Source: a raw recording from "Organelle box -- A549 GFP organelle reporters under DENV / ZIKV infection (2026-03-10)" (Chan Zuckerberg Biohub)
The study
Live A549 human lung adenocarcinoma cells, each well carrying one GFP-tagged organelle marker, are imaged in 3D every 6 h on a spinning-disk confocal, in two uninfected wells, one Dengue-virus well and one Zika-virus well. The collection lets organelles and cell shape be compared between conditions over time.

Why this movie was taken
It is one field of an uninfected control well (B2), one of 31 uninfected fields with this marker; it was not chosen for what it shows. Left: GFP-tagged H2BC21, a chromatin marker (grey, gamma 0.7; the brightest parts can saturate). Right: label-free phase of the same field, one plane, reconstructed from brightfield. Four frames, at 0, 6, 12 and 18 h after the first frame; 0.353 µm per pixel. GFP is a maximum projection that may not span the cells' whole depth. Bleaching, drift and focus were not corrected. Cells can move, divide or detach unseen between frames, so following single cells may be uncertain. Contrast is fixed across the movies with this marker.

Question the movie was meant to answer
Without virus, what do the number, position, shape and brightness of the nuclei, and the shape and spread of the cells, do over 18 h, as a baseline for the infected wells?

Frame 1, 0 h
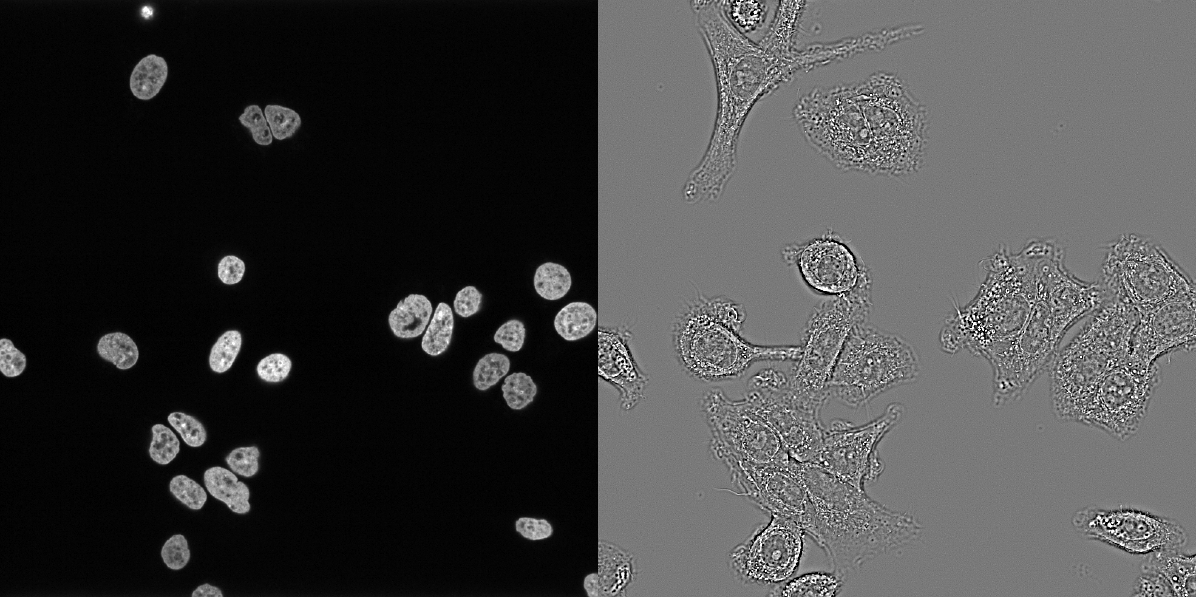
These A549 cells, a lung adenocarcinoma line, carry GFP on the core histone H2BC21, so the tag reports where chromatin lies and how tightly it is packed. In interphase, chromatin fills the nucleus except for nucleoli and other chromatin-poor spaces. It would condense into compact bars in mitosis, or into small dense bodies in dying cells. This well has no virus, so the series will show how much growth, division, death and migration occur anyway.

Nearly all of the roughly 25 nuclei are in interphase, with smooth outlines, dark probable nucleoli and small dense foci; no metaphase or anaphase figure is visible. The exception is a very bright body, about 5 µm wide, in a rounded, granular cell at the top edge. It could be pyknotic chromatin, or the dense nucleus of a rounded cell that lies only partly within the imaged depth; a mitotic plate would be larger. Two abutting nuclei lie within one broad outline: they may be a binucleate cell or two tightly adherent neighbours, since no cell border can be told from the nuclear edges between them. A few other nuclei are notched or lobed, which is common in this aneuploid line.

The culture is sparse: cells form flat islands with ruffled free margins, and elongated cells touching at the top edge stretch long processes across bare substrate. Several cells around the left island are still thick and rounded yet keep uncondensed nuclei, so they are probably weakly attached or not fully spread rather than in mitosis. There is ample room to spread and proliferate.

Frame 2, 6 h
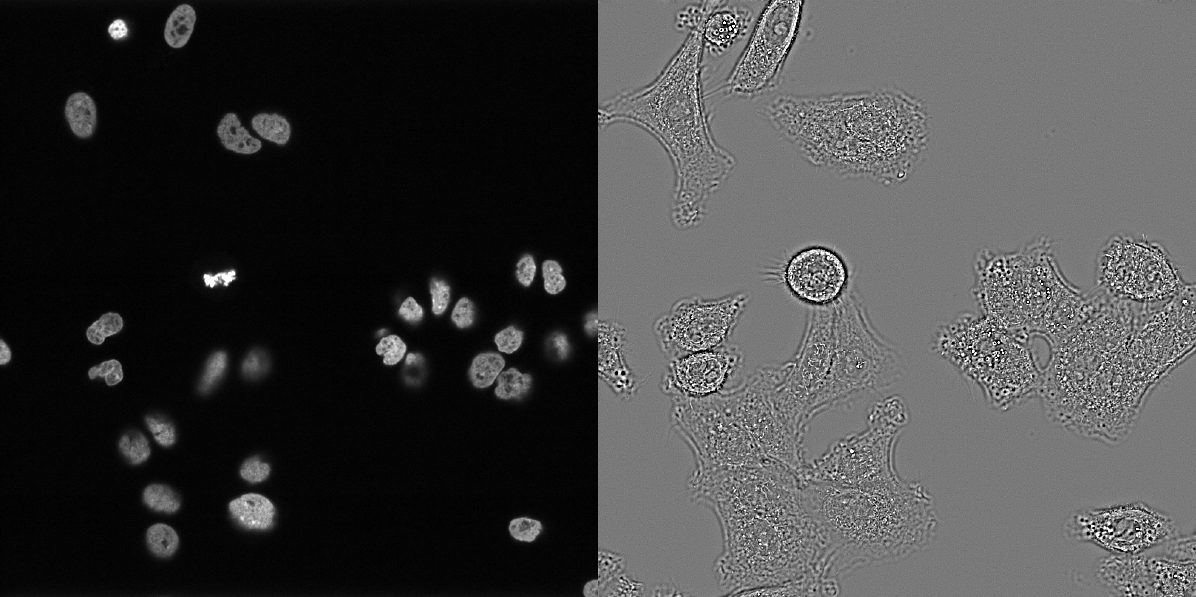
The culture is proliferating: a rounded cell above the left island is now in mitosis, its histone-GFP packed into one dense, ragged bar, a prometaphase or metaphase plate seen edge-on, with retraction fibres holding it to the substrate. It is probably the rounded cell of 0 h, whose nucleus was then uncondensed; rounding hours before condensation points to weak attachment first and mitosis later. It is unlikely to have been newly divided at 0 h, since A549 populations double in about 24 h (PMC7781920).

Beside that island, two small cells with lobed nuclei have replaced one cell, probably daughters of a completed division. The right island has gone from about eight nuclei to twelve, mostly smaller, again suggesting divisions, though migration may contribute and a few nuclei look small only because they are partly out of focus. One notched nucleus there has a small chromatin body beside it, either a micronucleus from missegregation or a lobe that leaves the imaged depth.

The two nuclei of the broad outline have separated slightly but show no clear border between them, so one binucleate cell and two adherent cells both remain possible. The compact nucleus at the top is no longer a featureless dense body: it is about 7 µm wide, holds more than twice the GFP recorded at 0 h and contains dark chromatin-poor spots. Simple pyknosis fits this poorly; at 0 h part of it probably lay outside the imaged depth.

The cultured cells cover more substrate, and rounded cells at the lower end of the left island have flattened into it. Blurred, dimmer nuclei, mostly in the left island, probably lie outside the imaged depth rather than having lost histone.

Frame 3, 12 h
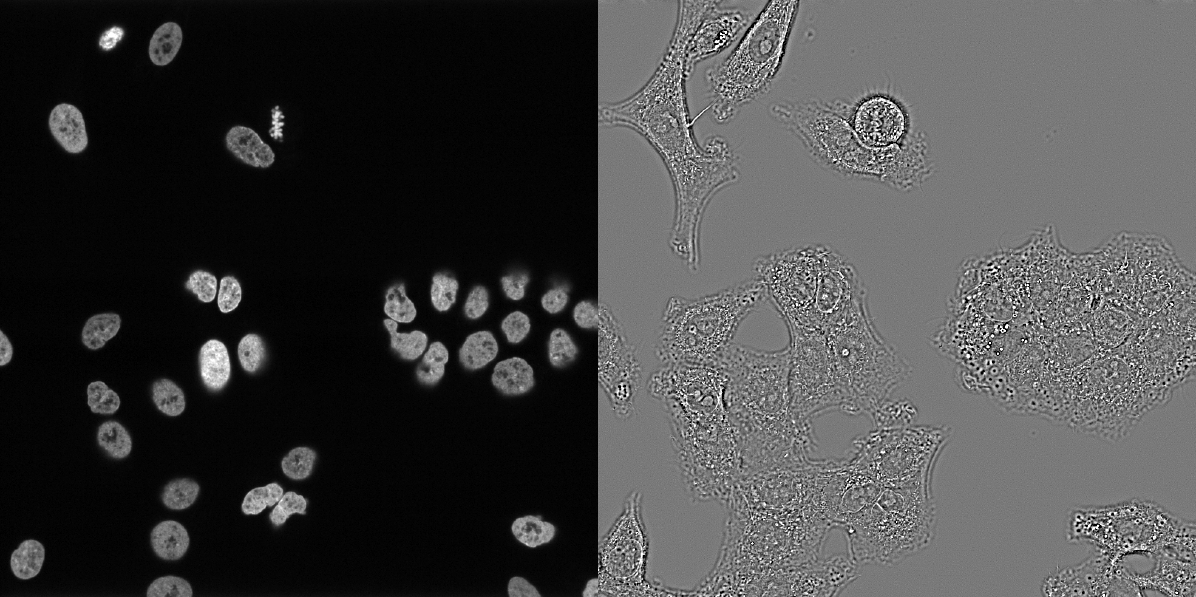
The culture keeps dividing. The mitotic cell from 6 h has probably finished: where it stood, two abutting interphase nuclei lie in flattened cells that have rejoined the island. Lower in that island, one large nucleus has been replaced by two lobed nuclei set against each other, probably another sister pair. Visible nuclei rise from about 30 to 36, partly through about three cells entering at the edges.

The isolated pair now behaves as two cells: one partner has rounded up behind a clear border, with a narrow metaphase-like plate and retraction fibres, while the other stays flat with a large interphase nucleus. Binucleation is therefore unlikely, since in fused cells a mitotic nucleus drives premature chromosome condensation in interphase nuclei sharing its cytoplasm (PMC6721583), and the neighbour's chromatin shows none.

The compact nucleus near the top edge is still very bright but larger and more elongated, and its cell has stretched out against its neighbour. An attached, spreading cell whose nucleus has not fragmented fits a stressed or unusually condensed survivor better than a dying one.

The right island keeps about twelve nuclei but has closed into a smoother, continuous sheet. The suspected micronucleus is no longer separate; a nearby nucleus carries a knob-like lobe, so it may have been a lobe. Nuclear buds of this kind can form in interphase or from chromatin bridges (PMC2851613). Nuclei blurred at 6 h are mostly sharp again, supporting the focus explanation.

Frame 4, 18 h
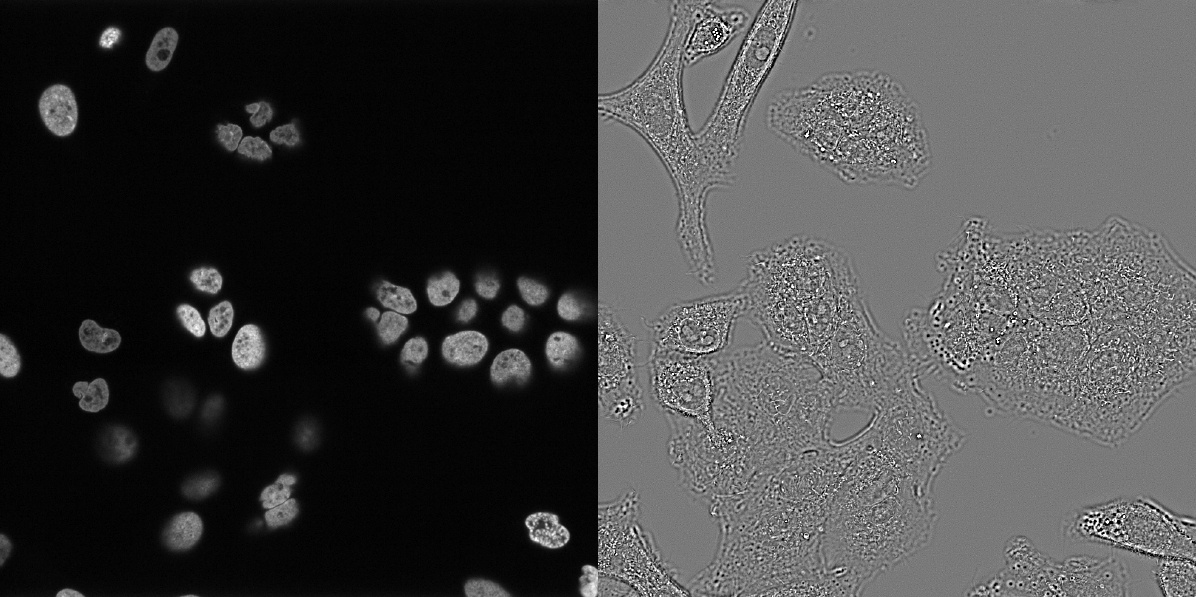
Proliferation continues: the isolated pair from 12 h is now a group of four smaller, irregular interphase nuclei of similar size, and the rounded mitotic cell has flattened back. The plate has probably resolved into two daughters, while its neighbour divided unseen within six hours; each of the four is about half the size of the neighbour's former nucleus. Two sister cells dividing nearly in step would explain this, but no borders are clear inside the shared outline, so incomplete cytokinesis in this latest round remains possible.

The next division has probably begun in the cell at lower right. Its nucleus, which has grown since 6 h, now holds coarse chromatin threads throughout and along the nuclear edge, with a dark probable nucleolus still present: this is the look of prophase, before the flat cell has rounded up. No metaphase or anaphase figure is visible.

The upper left island contains one more nucleus than at 12 h, so another division may have passed unseen there. The island has spread, narrowing its gaps, and its margin now almost meets the right island, whose dozen or so nuclei show no clear division. Its blurred nuclei lie beneath intact, flat cells, so focus rather than histone loss again fits. At the left margin of the right island a small rounded chromatin body again sits beside a nucleus, so whether it is a micronucleus or a lobe stays open.

The granular cell at the top has shortened, and its nucleus is smaller and dimmer than at 12 h but still compact. Persistence over 18 h rules out an ordinary mitosis, and without fragmentation or detachment it does not establish death either; a stressed survivor or slow degeneration both fit.

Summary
Histone GFP marks chromatin, so it shows nuclear size and shape, and when cells condense their chromosomes to divide. Uninfected A549 cells stayed attached, spread and proliferated. At 0 h about 25 nuclei, nearly all in interphase, lay in sparse islands. By 6 h a rounded cell had formed a mitotic plate, a single cell beside the left island had been replaced by two small cells with lobed nuclei, and the right island had gone from about eight nuclei to twelve. By 12 h the plate had probably become two interphase nuclei in flattened cells, and a second plate had formed in the isolated pair beside an interphase partner, showing that these were probably two cells. By 18 h that pair was a group of four nuclei, so both partners probably divided, at different times, and a nucleus at lower right had probably entered prophase. Visible nuclei reached about 40, with some arriving at the edges. The islands spread until their margins nearly met, and the right island became a continuous sheet. One granular cell kept a compact, bright nucleus throughout, and no complete death was seen.

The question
This movie answers it partly. Number is clearest: nuclei rose from about 25 (0 h) to 30, 36 and about 40, through division and entry. Plates at 6 and 12 h and a probable prophase at 18 h show active mitosis. Interphase nuclei stayed mostly oval, with some lobed, especially after probable divisions; they shifted modestly within the islands. Rounded cells flattened, and the area covered by cells rose steadily, from about 38% to 55% of the field. Brightness is the weakest measure: condensation explains the bright plates, but left-island nuclei blurred and dimmed at 6 and 18 h, sharp at 12 h, reflect focus, which also distorts apparent nuclear size. Six-hour gaps hide anaphase and cytokinesis here, and one field cannot set the variation expected between uninfected fields.

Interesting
1. The isolated pair divided out of step, yet its four nuclei share an outline without clear borders. At 12 h a border separated the rounded mitotic cell from its partner, so tightly adherent cells are likely; incomplete cytokinesis in the last round is still possible. Membrane labelling, dye transfer and imaging every few minutes would test this.

2. A small chromatin body beside a nucleus at the left margin of the right island at 6 h looks like a knob at 12 h, and a small body is there again at 18 h. This could be a micronucleus from missegregation or a lobe whose connection leaves view. I have low confidence, including that it is the same nucleus. Full-depth stacks with lamin and centromere staining would decide.

3. The compact nucleus at the top enlarged between 0 and 12 h, mostly by 6 h, when its recorded GFP also more than doubled, then shrank somewhat by 18 h while its cell elongated and shortened. The early gain is more likely the nucleus coming into the imaged depth than new histone. It never fragmented and its cell stayed attached, so I moderately favour a stressed survivor over a stalled death. Caspase and membrane-integrity dyes, with longer tracking, would separate them.

